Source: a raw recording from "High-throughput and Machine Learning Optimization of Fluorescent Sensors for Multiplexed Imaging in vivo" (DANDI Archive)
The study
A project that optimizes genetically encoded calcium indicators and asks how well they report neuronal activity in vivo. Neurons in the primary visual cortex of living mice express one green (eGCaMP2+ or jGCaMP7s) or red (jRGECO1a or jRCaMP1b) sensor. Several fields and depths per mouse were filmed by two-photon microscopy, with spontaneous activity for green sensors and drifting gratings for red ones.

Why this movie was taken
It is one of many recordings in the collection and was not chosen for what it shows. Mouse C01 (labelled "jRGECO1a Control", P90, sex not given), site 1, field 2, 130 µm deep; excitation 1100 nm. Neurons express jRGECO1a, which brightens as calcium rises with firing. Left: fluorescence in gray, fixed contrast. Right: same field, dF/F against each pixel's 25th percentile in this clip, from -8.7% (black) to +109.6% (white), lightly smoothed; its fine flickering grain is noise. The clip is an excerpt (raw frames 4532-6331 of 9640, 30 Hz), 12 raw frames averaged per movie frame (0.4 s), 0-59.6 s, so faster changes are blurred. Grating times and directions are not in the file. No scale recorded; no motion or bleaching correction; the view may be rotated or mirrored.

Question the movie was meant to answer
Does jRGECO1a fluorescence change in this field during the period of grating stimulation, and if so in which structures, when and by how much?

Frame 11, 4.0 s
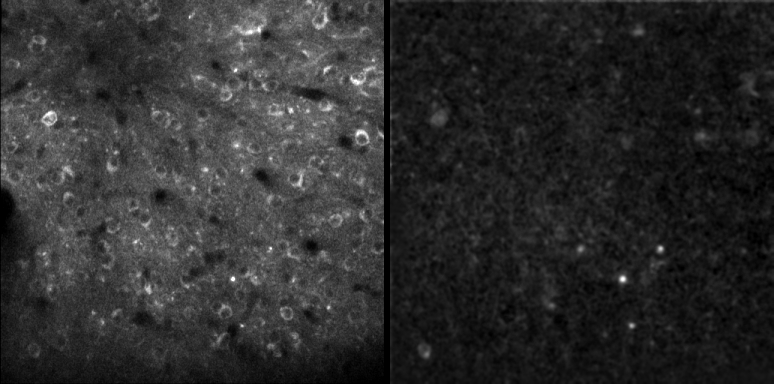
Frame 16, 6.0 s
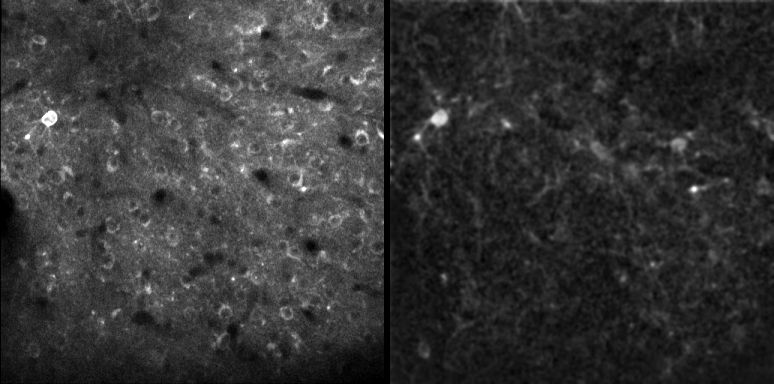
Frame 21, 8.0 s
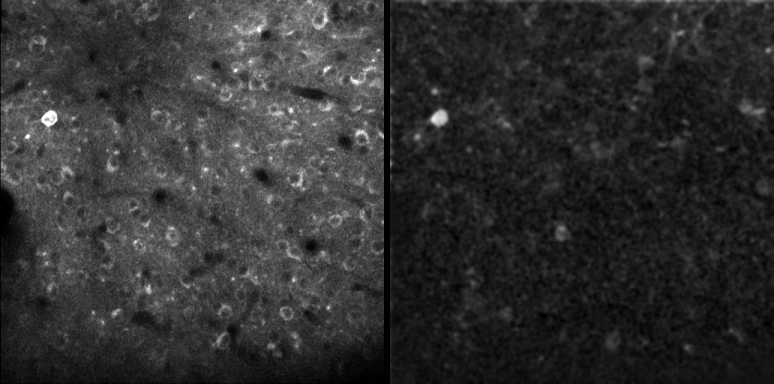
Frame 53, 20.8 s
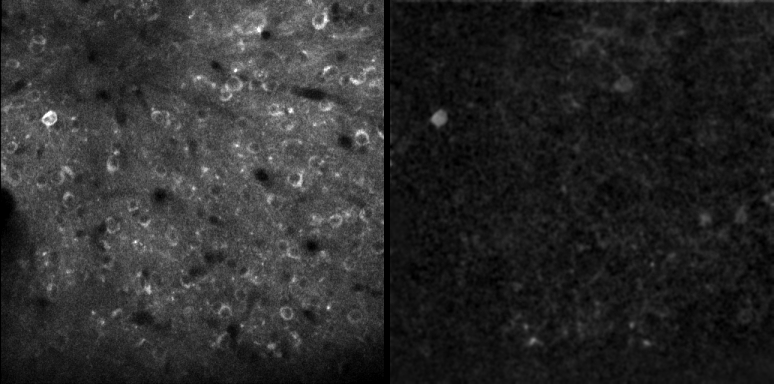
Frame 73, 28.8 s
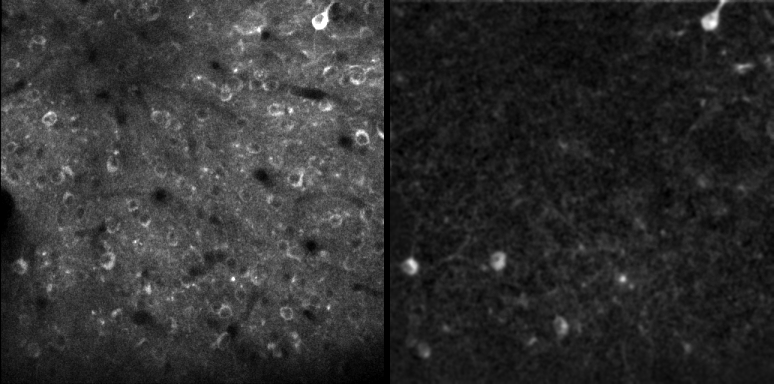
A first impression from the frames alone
The bursts called off-rhythm may form a second, sparser response about 5.6 s after each broad neuropil rise. The notes treat firing between the broad rises as mostly spontaneous. Measured from the rises at 6, 14, 22, 30, 38 and 54 s, notable bursts fall near 11.6, 20.0, 27.6-28.4, 35.6-36.4, 43.6 and 59.2-59.6 s, about 5.6-6.4 s later in each case. The far-left rise at 3.6 s and faint neuropil rise at 4.0 s fit the same phase. Smaller neuropil rises accompany the events near 36, 43.6 and 59.6 s. If gratings last 4 s and alternate with 4 s blanks, this could be a delayed offset response carried by a different subset, although a lag of 1.6 s or more after offset would be long. The cycle after 46 s mostly lacks it (51.6 s is quiet; the right-edge soma is bright at 50.8 s). The events were picked by eye and other bursts fall at other phases, for example 24.8, 34.4 and 40.4 s, so chance remains possible.

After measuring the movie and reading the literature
Weak, unproven second rise between visual stimuli
In a mouse's visual cortex the background glow of nerve fibres rose slightly in most of seven pauses between what are probably moving-stripe stimuli, but the firing of individual cells did not reliably follow that timing and five other recordings gave only weak, mixed support, so chance or ongoing activity is still the likelier reading.

The cause cannot be tested here: grating times are missing and the clip holds 7 of about 40 cycles. The question was whether neurons of mouse visual cortex fire a second time, about 5.6 s after the broad activation that recurs every 8 s.

The named bursts are real. The right-edge soma brightens by about 75% at 11.2-11.6 s, the far-left soma by about 64% at 20 s, and other cells near 28, 36, 43.6 and 59.2 s.

Somatic timing is not established. At lag 5.6-6.4 s I count 47 onsets against 39.3 expected (p=0.088; 0.58 once choice of lag is allowed for), mostly from 2 of 7 cycles. Other detector settings give corrected p of 0.29-0.79. Several measurements lean the other way: uncorrected p is about 0.035 at 3 of 5 settings, the best lag is always 5.6-6.0 s, frames with five or more onsets are late ones (3 of 7 cycles, corrected p=0.21), and 16 cells repeat across cycles against 9.8 by shuffle (p=0.013). The main peak is found easily by the same method.

A separate cell subset is not supported: 33 of 42 cells with such an event also fire with the main rise.

The neuropil is more suggestive. With active spots masked, it is 2.9% higher at lag 6.0-6.8 s than at 4.4-5.2 s, positive in 6 of 7 cycles, p=0.001 against a decay-only null. The lag was read from this same clip, however, and after lag correction rises give p of about 0.05. Brightness jitter after 40 s contributes to the later events, but the first four cycles show the rise too (corrected p=0.061).

Replication is weak. Two of five other recordings, both from the jRCaMP1b mouse, reach p<0.05 uncorrected. The same mouse's second field does not. Pooled, the five give p=0.043, 0.059 or 0.21 depending on the measure.

Folding by raw frame places the main rise at phase 3.8-5.1 s in 6 of 6 recordings, consistent with a 4 s blank then a 4 s grating (PMC4846379). The second rise would then come about 2-3.7 s after the grating ends. This is inferred. A late reactivation after a brief flash is published (PMC4537103), at shorter delay.

I favour ongoing activity and chance alignment (75%), leaving about 18% for a weak stimulus-locked rebound. All 40 trials of the raw recordings, motion-corrected, would decide.

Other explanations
1) Stimulus-locked late rebound or offset response, mainly neuropil, with few cells (about 18%). For: neuropil p=0.001-0.019 in this clip, pooled others 0.04-0.21; 16 repeating cells vs 9.8; best lag always 5.6-6.0 s. Against: corrected onset p=0.29-0.79; nothing in the same mouse's other field or in other2 and other5; lag of 2 s or more after presumed offset.
2) The first reader's version, carried by a different subset (about 5%, within rival 1). Against: 33 of 42 cells shared. For: cells without such events join the main rise more often (56/60 vs 33/42, p=0.036), but spots were selected for having some event, which biases this; two cells noted at 59.6 and 36 s have few main-phase rises.
3) Motion, focus or brightness jitter (about 7% as main cause, likely a contributor late). For: frame-to-frame neuropil SD doubles after 40 s (4.7 vs 2.2%), and rises at 43.6 and 59.2 s follow brief troughs. Against: the first 4 cycles, mostly before the jitter, still show neuropil rises at lag 5.6 s (p=0.005; corrected 0.061), and somata rise against their surround.
4) Expectation of the next grating: neuropil in this clip falls again before the next rise, unlike a ramp.

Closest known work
PMC4537103 (opened at passages), nearest for the biology: mouse V1 shows a late reactivation starting hundreds of ms after a 0.05 s flashed grating and lasting about 2 s. Same: a delayed second V1 activation. Differs: brief flash, shorter delay; membrane potential and somatic spikes or calcium, not neuropil. 
PMC4846379 (opened at passages), nearest for the preparation: same two red sensors in V1, 4 s blank + 4 s grating, 40 trials; jRGECO1a half-decay 390 ms after stimulus end; the passages read mention no second response. 
PMC7237886 (opened): passages found did not address offset. PMC8057817 (abstract only): OFF responses in auditory cortex. 
Left as new, if real: a weak neuropil rise about 2-3 s after a 4 s grating ends.

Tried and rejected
Whole-clip phase histogram: its null includes the main peak, so it was replaced by rest-window shuffles. Linear detrending of neuropil (p=0.028) and positive-rise shuffles (corrected p 0.047-0.063 in other4, other5, other6) favour late lags because the evoked signal is decaying; they were replaced by a decay-only null, under which other5 disappears. Pooled late-vs-early onsets share that bias. Subset-overlap test: selection-biased. An earlier masked-neuropil script failed and was rerun.
My first report said 'not real' and an 85% explanation; checks did not allow that, and both were lowered.
Could the processing have made it? The clip is a single plane, no projection. Averaging 12 raw frames limits timing to 0.4 s but cannot create an 8 s rhythm. The dF/F panel clips at 109.6% in at most 0.26% of its pixels in any frame. The 60 s excerpt leaves 7 cycles, so chance alignment is the main risk; uncorrected motion is the second.

